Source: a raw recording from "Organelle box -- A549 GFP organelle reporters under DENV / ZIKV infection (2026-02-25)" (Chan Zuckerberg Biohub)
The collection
Live A549 human lung adenocarcinoma cells, each well carrying one GFP-tagged organelle marker, were imaged in 3D on a spinning-disk confocal in two uninfected wells, a Dengue-virus well and a Zika-virus well, to follow organelles over time under each condition.

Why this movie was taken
It is one of 8 Zika-condition fields for this marker, all from well D3; fields may overlap and are not independent replicates. It was not chosen for what it shows. Left panel: GFP-tagged NCLN, an endoplasmic reticulum marker, as a maximum projection that may miss part of the cells' depth (gamma 0.7, fixed contrast, brightest parts can saturate). Right panel: label-free phase of the same field, one plane, reconstructed from brightfield. No channel reports which cells are infected. There are only 4 frames, at 0, 6, 12 and 18 h after the first frame; filming began a few hours after virus was added, exact delay and dose not given. Cells can move, divide or detach unseen between frames. Scale 0.352 µm per pixel. No correction for bleaching, drift or focus.

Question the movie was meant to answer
Do the NCLN-GFP signal and the cells' appearance in phase change over 18 h in the Zika condition, and if so, how and in which cells?

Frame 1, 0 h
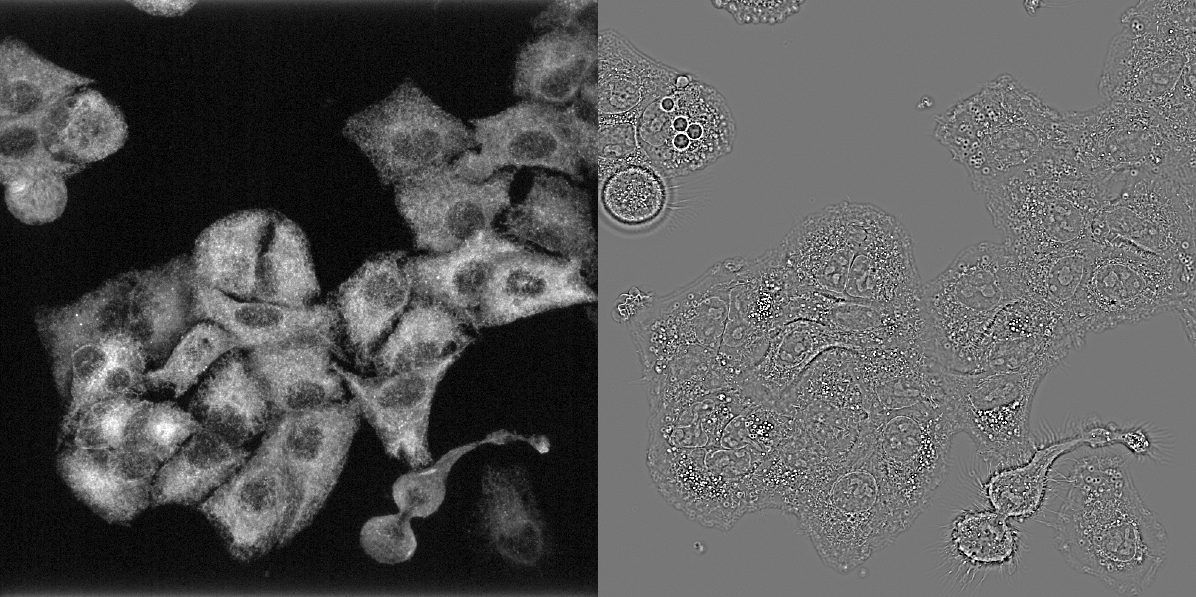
These A549 lung epithelial cells carry GFP on nicalin (NCLN), an ER membrane protein. From other work, nicalin belongs to the machinery that helps ribosomes insert multi-spanning membrane proteins (PMC7505659). Zika needs this same organelle: flavivirus genomes are translated into one polyprotein at the ER membrane, and replication compartments form there as invaginations (PMC8041242), which in A549 cells can cluster on one side of the nucleus (PMC13288479). The experiment asks whether the ER network, and then the cells' shape and survival, change as infection could progress.

Most cells look intact, spread and joined into islands. Their ER fills the cytoplasm as a fine, grainy mesh, leaves the nuclei dark and thins toward the edges. NCLN level differs between neighbours, probably through uneven expression or cell thickness. Two adjacent cells low in the large island already have dense NCLN patches beside their nuclei; these could be early viral remodelling, but equally thick or crowded ER. Phase shows refractile granules clustered in several cells, probably lipid droplets or lysosomes; uninfected fields have similar granules at this time.

In the left-hand island, one spread cell holds four round, vacuole-like bodies about 5 µm across that exclude NCLN, and a fully rounded cell sits at the island's rim. Apart from the islands, two contracted bodies joined by a narrow neck, one with a long process, bristle with retraction fibres. Neither the round cell nor the pair shows a clear dark nucleus, which would suit division, though stress or infection could also explain the rounding. With virus already present for hours, this is not an uninfected baseline.

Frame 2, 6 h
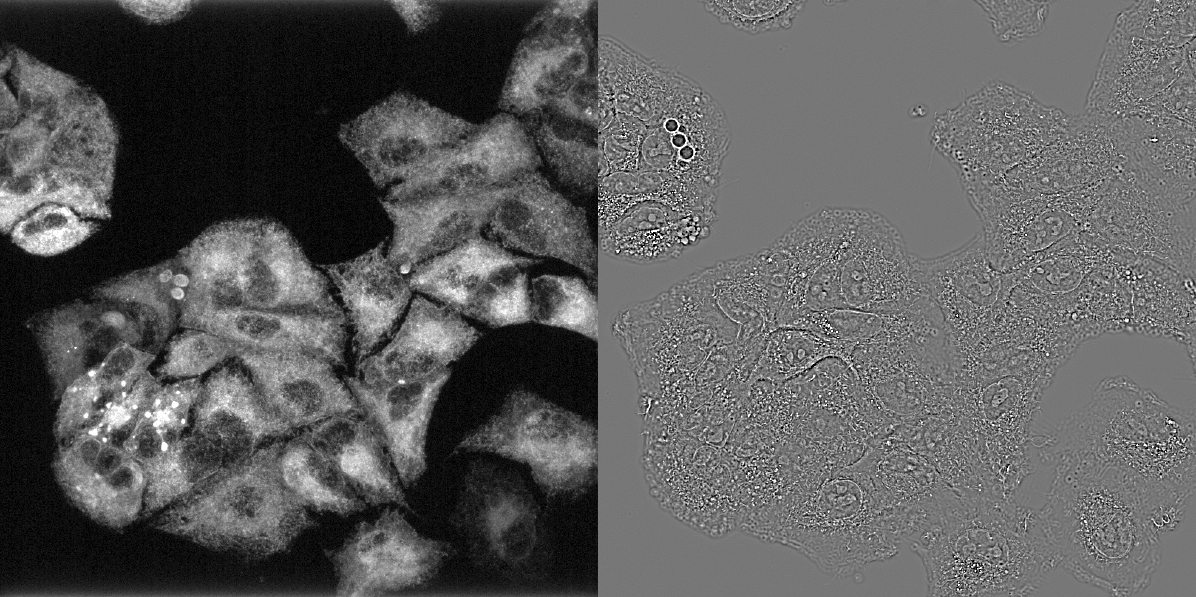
The ER has reorganised sharply in the two neighbours that already had dense NCLN patches. Each patch is now a very bright, clumped mass beside the nucleus, with compact globules scattered through the surrounding mesh. This weakens the earlier alternative of simply thick ER and favours membrane or NCLN gathering into discrete structures. Clusters of flavivirus replication membrane are a plausible cause: in other Zika-infected cells the ER clusters at several sites at once (PMC10754076). ER stress or aggregation of the tagged protein could look similar, and nothing here marks virus. Both cells remain spread in the island.

Lower in the same island, two adjacent cells now show smooth, dense juxtanuclear patches, resembling the first pair at 0 h; two neighbours at the rim of the right-hand island have gathered their ER in the same way. These may be at an earlier stage. Most other cells keep a fine ER mesh.

The contracted pair is gone and spread cells occupy that area, while a flattened cell lies where the rounded one sat. Re-spreading, perhaps after division, is likely, so that early rounding need not have meant death. Three hollow NCLN-positive bodies lie over a dim, spread cell near the large island's margin; they may be shed blebs resting on it or swollen ER. The refractile granule clusters have faded in phase, but they fade equally in uninfected fields, so this is not a sign of infection.

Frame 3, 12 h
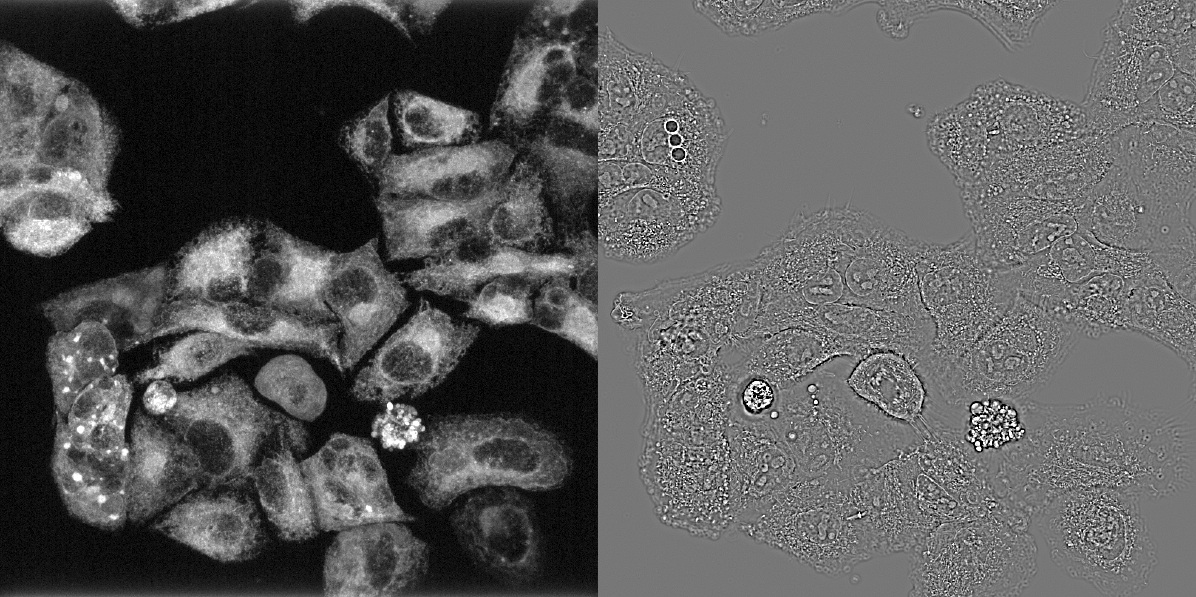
The ER is drawing in from the borders of many cells while the sheet of cells itself holds. Dark seams now separate neighbours in NCLN, and in the upper part of the right-hand island two cells keep only a dense ring around the nucleus and a sparse outer mesh. Yet phase shows cytoplasm across most of these seams, so the peripheral ER has thinned more than the cells have parted. Several other cells gather NCLN beside the nucleus while keeping a peripheral mesh. Spreading Zika remodelling fits, but so do stress and shape change.

Some cells are being lost. Where two neighbours met at the large island's right edge, one spread cell remains beside a shrunken cluster of bright, NCLN-positive blebs that is strongly refractile in phase. This looks like apoptotic breakup, probably of the missing neighbour. A contracted cell with smooth, nearly uniform NCLN and retraction fibres could be entering mitosis or detaching.

The clumped masses of the original pair have given way to separate globules in a strip of cytoplasm along the island's left edge, holding several nuclei with unclear borders. Where the inner member of the pair lay there is now a compact, granular, NCLN-rich body about 11 µm across, beside a cell with ordinary mesh; that member probably died. The globules in the strip may be its partner's or may have arisen in the cells below and above. The second pair does not show the expected bright masses, only a few puncta in one cell now there, which weakens the staged-progression idea.

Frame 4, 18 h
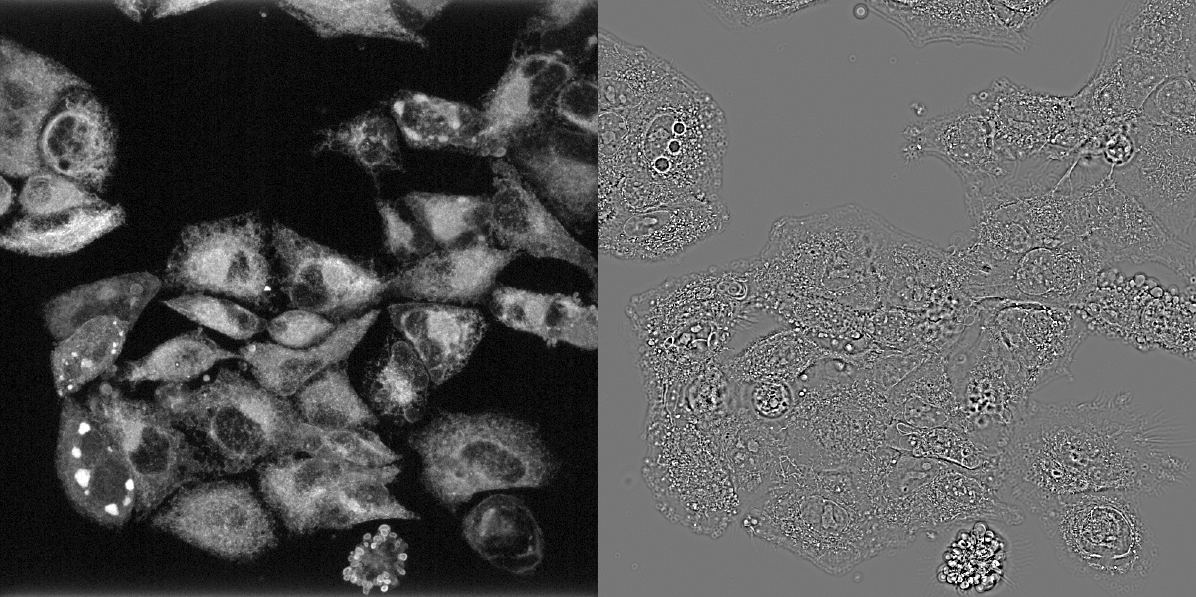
The ER is now concentrated near the nucleus in more cells, especially in the right-hand island. Cells that were broadly meshed at 12 h hold their NCLN in narrower, dense, smooth masses, although phase shows cytoplasm extending beyond them. Two touching cells have a compact central NCLN mass, ragged peripheral ER and dark, lobed, probably nuclear regions curving around the mass. In other Zika-infected A549 cells, replication membranes and modified ER cluster on one side of the nucleus (PMC13288479), so this fits infection, though stress or contraction could do it. The vacuole-bearing cell, too, now has a dense ER ring around its nucleus and vacuoles.

Compact bright NCLN bodies are no longer confined to the left strip: in the upper right-hand island, a cell that had a smooth perinuclear ring at 12 h now carries several around its nucleus. In the strip, the lower cell holds fewer, larger bodies, the biggest rising from about 12 to 28 µm², while its upper neighbour keeps small puncta. Total body area in the strip is unchanged since 12 h as their number falls, which suggests coalescence rather than dispersal.

Death is spreading. Two dense-ER neighbours at the right-hand island's rim, gathered since 6 h, are blebbing. The spread cell at the lower edge has gone and a larger bleb cluster lies in its place, so this is probably a new death; the earlier bleb cluster has left. A broad cell in the upper right-hand island has vacated its place, with a refractile round body and tethers left across it. The granular body by the strip persists but has lost most of its NCLN, and a second has appeared within the strip. The smooth contracted cell is gone; smaller cells nearby could be its daughters.

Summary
Nicalin sits in the ER membrane, where it helps insert multi-spanning proteins. Zika, from other work, makes its polyprotein and builds replication compartments in this same organelle.

At 0 h, hours after virus was added, most A549 cells were spread with a fine NCLN mesh, but two neighbours already had dense juxtanuclear patches. By 6 h that pair held bright clumps and globules, and a few other cells had gathered ER beside the nucleus. At 12 h globules lay in a strip of cytoplasm along the island's edge, while one of the original pair had probably died. At 18 h fewer, larger bodies remained in the strip's lower cell, and a cell in the right-hand island had formed similar ones.

From 12 h, ER thinned at many cell borders and concentrated near the nucleus. Two apparently dying bodies stood out at 12 h; by 18 h there were more, including a blebbing pair whose ER had been dense since 6 h. The contracted pair of 0 h was replaced by spread cells at 6 h, so rounding was not always fatal.

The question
Yes, both signals change over 18 h, but unevenly. NCLN gathers into bright bodies in a few cells and beside the nucleus in many, mainly in the right-hand island, while others keep an ordinary mesh. The brightest tenth of the cell area holds 24% of the signal at 0 h and about 28% at 18 h; in three uninfected fields this share falls, and no such bodies are seen. Two other Zika fields show no steady rise in the share, though one has many bright bodies. In phase, strongly refractile material falls by 6 h in every field, then climbs by 18 h to about 3200 µm² here, against 400 to 1200 µm² in the uninfected fields and 1800 to 4200 µm² in the other Zika fields. Most cells stay attached.

The contrast with uninfected wells makes a Zika effect likely, but all Zika fields come from one well, infected cells are unmarked, filming began after virus addition, and six-hour gaps make identities uncertain. Projection and focus also limit comparison.

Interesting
1. The strip's NCLN bodies appear to coarsen: from 12 to 18 h their number falls from about 34 to 23 while total area stays near 140 µm². In other Zika-infected cells, ER clusters grow and merge as they converge on the nucleus (PMC10754076), so this could be viral, or aggregation of tagged ER protein. It is not free of death: granular bodies appear beside the strip at 12 h and within it at 18 h. Coarsening is moderately sure, cell identity and mechanism are not. Test with minute-scale imaging, FRAP, a second ER marker, dsRNA staining and correlative electron microscopy, beside mock wells.

2. Most dark NCLN gaps inside the islands at 12 h overlie textured cytoplasm in phase, so the ER retreats before the cell edge does. The large gap in the upper right-hand island at 18 h is different: a whole cell has left it, with tethers and a round body remaining. ER withdrawal is fairly sure, its cause is not; test with membrane, microtubule and junction markers.

3. Large round vacuole-like bodies in one left-hand cell number four at 0 h and three from 6 to 18 h, staying about 5 µm across and free of NCLN, though by 18 h the ER forms a dense ring around them and the nucleus. This argues against rapidly expanding vacuolation; they may be stable lysosomes, droplets or engulfed material. Persistence is fairly sure, identity is not. Test with LysoTracker, lipid dye and a fluid-phase tracer.

